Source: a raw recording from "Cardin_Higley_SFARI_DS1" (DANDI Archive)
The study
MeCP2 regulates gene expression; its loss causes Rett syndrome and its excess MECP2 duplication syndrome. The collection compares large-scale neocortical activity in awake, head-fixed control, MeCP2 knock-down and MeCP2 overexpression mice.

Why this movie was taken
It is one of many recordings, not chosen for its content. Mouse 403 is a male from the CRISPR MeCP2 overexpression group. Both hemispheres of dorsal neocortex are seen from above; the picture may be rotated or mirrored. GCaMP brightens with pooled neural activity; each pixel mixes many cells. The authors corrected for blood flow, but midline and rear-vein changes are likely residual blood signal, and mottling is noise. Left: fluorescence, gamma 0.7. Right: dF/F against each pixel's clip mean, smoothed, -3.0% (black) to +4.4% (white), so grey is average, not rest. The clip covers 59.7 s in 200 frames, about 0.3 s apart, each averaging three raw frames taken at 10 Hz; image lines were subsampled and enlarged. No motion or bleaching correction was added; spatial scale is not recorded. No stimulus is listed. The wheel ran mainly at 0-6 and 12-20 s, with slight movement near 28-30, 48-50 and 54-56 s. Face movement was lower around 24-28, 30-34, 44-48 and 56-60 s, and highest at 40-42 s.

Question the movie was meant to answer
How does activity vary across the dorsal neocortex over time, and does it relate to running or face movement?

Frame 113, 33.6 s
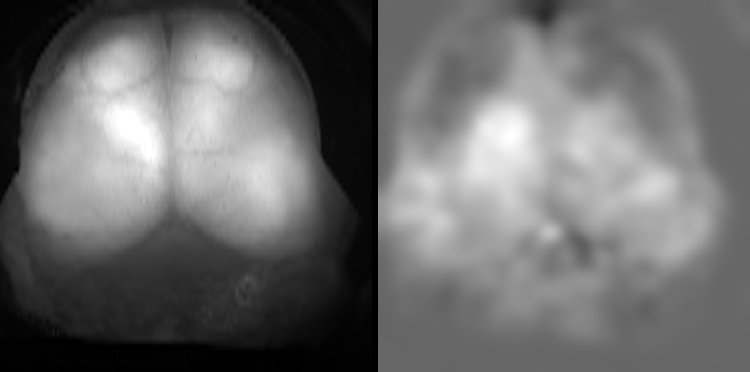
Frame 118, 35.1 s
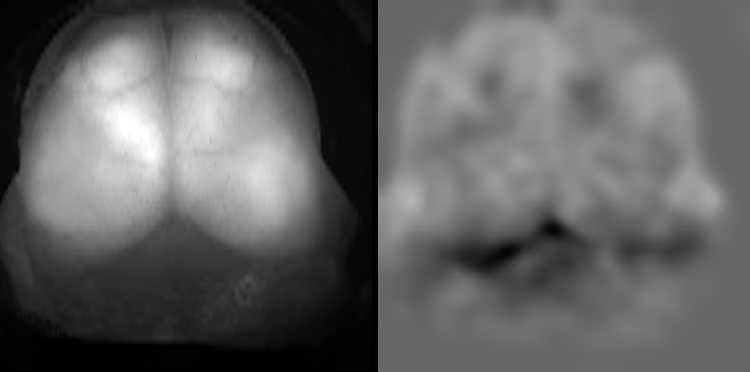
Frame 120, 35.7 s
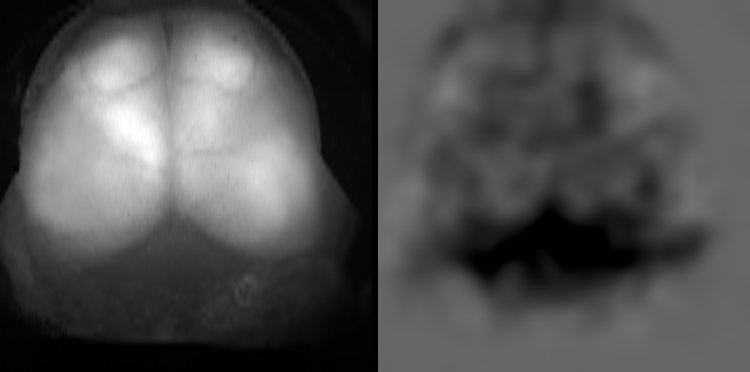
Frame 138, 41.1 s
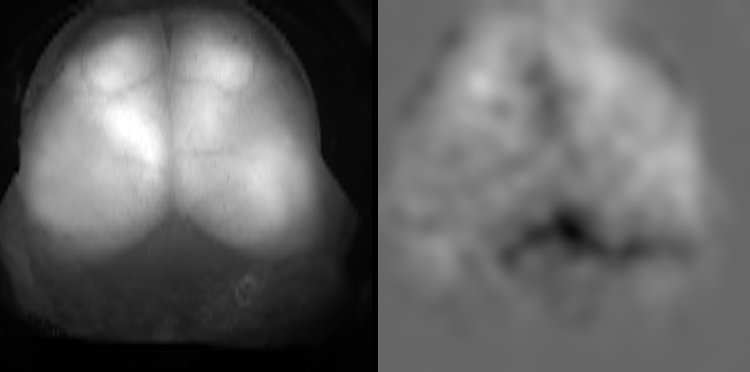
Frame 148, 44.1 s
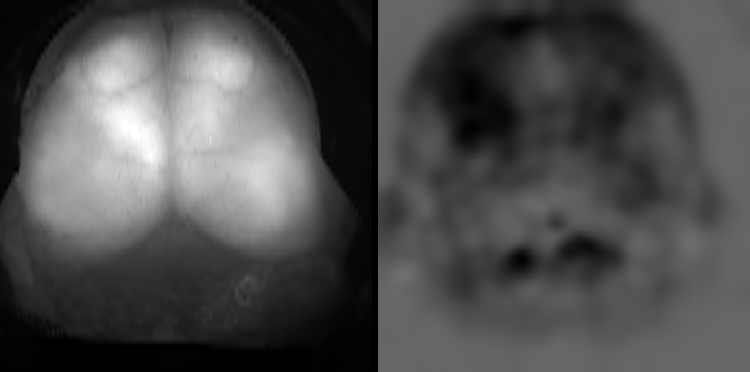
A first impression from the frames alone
Frontal cortex activates alone while the rest of the cortex sinks, before the listed face-movement peak. Seen: from about 38.4 s one anterolateral frontal patch and then its counterpart rise, the leader to near 4% above average at about 39 s, while the other areas are at or below their averages. The rear veins stay dark throughout, and the wheel is listed as still. A weaker, well-matched pair appears at 51.3-51.9 s and a faint one at 22.8-24.0 s. Known: anterolateral motor cortex in mice takes part in preparing licking. Inference: a bilateral premotor network can enter an active state while the rest of dorsal cortex is in a lull, so one global arousal variable cannot describe this cortex. Opposite changes elsewhere may mean active suppression or simply independence.

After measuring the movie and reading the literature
Paired frontal patches stay active as cortex dims
In one mouse, a matching pair of patches at the front of the brain surface brightened for about two seconds and stayed bright while the rest of the visible cortex, which had risen with them at first, faded again; in this mouse, but not in four others, the patches tended to be bright when the face was moving.

What could not be tested comes first: there is no blood reference channel, mouth or whisker trace, atlas or 10 Hz data here, so area identity, neural origin and cause are inferred.

The mouse cortex usually brightens and dims as one sheet; in this clip the shared component carries 71% of the variance. The first reader noticed a departure: a pair of anterolateral frontal patches lit while other areas were dull. The patches are real. They stand out at about 37.8-40.5 s, reaching +3.8% on the picture's left and +2.6% on the right, and appear in the unnormalised fluorescence too. Nothing saturated and the image barely moved. With the shared signal removed, the two sides follow one another at r = 0.94; central and posterior pairs are also symmetric (0.81, 0.87), but the frontal residual is largest.

The wording needs correcting. In the main event the rest of cortex ended about 1% above its pre-event level, while the front rose 3%: both rose together, then the front stayed up as the rest faded. At 51-52 s the front did not rise; the rest fell around it. Because the display shows change from the clip mean, it makes such decay look like sinking. Front and rest are positively correlated in 6 of 6 movies, and opposed frames are no commoner than time-shifted traces give. Independence is enough; suppression is not supported. Sustained opposition occurred 3 times here and in 0 of 5 other movies.

'Before the face movement' is not established either. The face was already moving, and the frontal signal follows it best without delay, in 2-s bins. In this clip the front tracks the face and not the wheel (0.74, 0.00), while the rest tracks the wheel (0.64) and, less, the face (0.49). With rest and wheel held constant, the frontal-face link is 0.73 here and 0.75 in the same mouse's second clip, but between -0.49 and +0.14 in the four other mice, where the rest of cortex carries the face link instead. The claim is therefore kept for 1 of 5 mice.

I conclude that in mouse 403 a probable orofacial premotor network is partly independent of cortex-wide activity and accompanies facial movement (about 60%).

No source paper was found. The nearest known work, PMC13345138, already describes bilateral frontal motor patterns opposed to posterior cortex and tied to movement; PMC8285666 separates ALM from global activity, and PMC11136495 shows varied area relations to arousal. What is left is one more calcium example. One clip per other mouse cannot test an effect of MeCP2.

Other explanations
1. Active suppression of other cortex coupled to frontal activation: about 5%. For: the rest falls while the front is up at 38.4-40.2 and 51-52 s. Against: positive correlation in 6 of 6 movies, no excess of opposed frames, and in the main event the rest stays above its pre-event level.
2. Preparatory activity leading the 40-42 s face maximum: about 15%, cannot be excluded. For: order in this single event. Against: face already at 49-62, front high again at 41.4-42.6 s, best correlation at zero lag.
3. Residual blood signal or correction error: about 12%. For: rear veins strongly dark; frontal residual correlates 0.41 with the midline in both mouse-403 clips; no reference channel. Against: blob-shaped patches, rise within about 1 s, inconsistent relation to the rear vein (-0.26 and +0.35).
4. A non-facial cause (posture, forelimb, internal state), with the face link incidental: about 20%. For: face link in 1 of 5 mice, middling face score in the key bin. Against: recurs in both clips of that mouse.
5. Motion, saturation or display artefact: under 3%.
6. MeCP2-overexpression effect: cannot tell; strongest in one overexpressing mouse, but only one control and one knock-down clip.
Rivals 1, 2 and the best explanation can overlap, so percentages do not sum to 100.

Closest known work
Nearest: PMC13345138 (opened by passages). Awake head-fixed mice, widefield voltage imaging: anterior-posterior anticorrelation within hemispheres, a bilateral M1/M2 co-activation pattern, 'state and anti-state' pairs, and their relation to face, nose and paw movement. Same: bilateral frontal motor pattern separate from posterior cortex at rest and in movement. Differs: voltage, group statistics, global signal regression (which favours anticorrelation). Left as new: only a single-mouse calcium example confined to anterolateral frontal cortex, with positive overall correlation when no global signal is removed.
PMC8285666 (opened by passages): widefield calcium, delayed licking; localised ALM delay activity while global activation was largely ascribed to preparatory movements, plus suppression of orofacial areas. Differs: trained task.
PMC10120783 (opened by passages): widefield calcium, spontaneous locomotion; further rise in the most anterior M2 at stopping. Resembles the 51-52 s event after slight wheel movement.
PMC6510533 (opened by passages): ongoing activity is largely bilateral; M2 less so during a task. No frontal-versus-rest opposition in the passages read.
PMC11136495 (opened by passages): movement and arousal relate heterogeneously to cells across dorsal cortex.
PMC7179949 (opened by passages): frontal widefield components decode lick direction and change before and after licks.
PMC10255067 (opened by passages): ALM units around spontaneous licking; no cortex-wide view.

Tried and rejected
Saturation, motion and normalisation: rejected. Anticorrelation or suppression, by circular shifts with fixed and SD-scaled thresholds: not supported. Lead over face movement: best at zero lag, resolution too coarse. Rear-vein-driven residual: inconsistent sign. Face link as a general rule: 1 of 5 mice. Mirror symmetry as unique to the front: rejected, posterior and central pairs are also symmetric (0.87, 0.81). Slow drift: residual-face link survives detrending (0.64 and 0.67 in mouse 403).
Processing: the 3-frame averaging, line subsampling and 5-px smoothing could not create a paired local rise lasting about 2.5 s, but blur patch edges and the one-frame left-right difference. dF/F against the clip mean decides which areas look 'below average', and so makes the 'sinking'; changes from pre-event level were measured for that reason. The clip is a 60-s excerpt, so event frequency cannot be generalised. Effects of the authors' blood correction cannot be tested without the reference channel. Regions were placed by eye; the six 'rest' regions had the same coordinates in every movie, so cross-movie values are approximate. The maps in a check use the frontal seed and are bright there by construction.

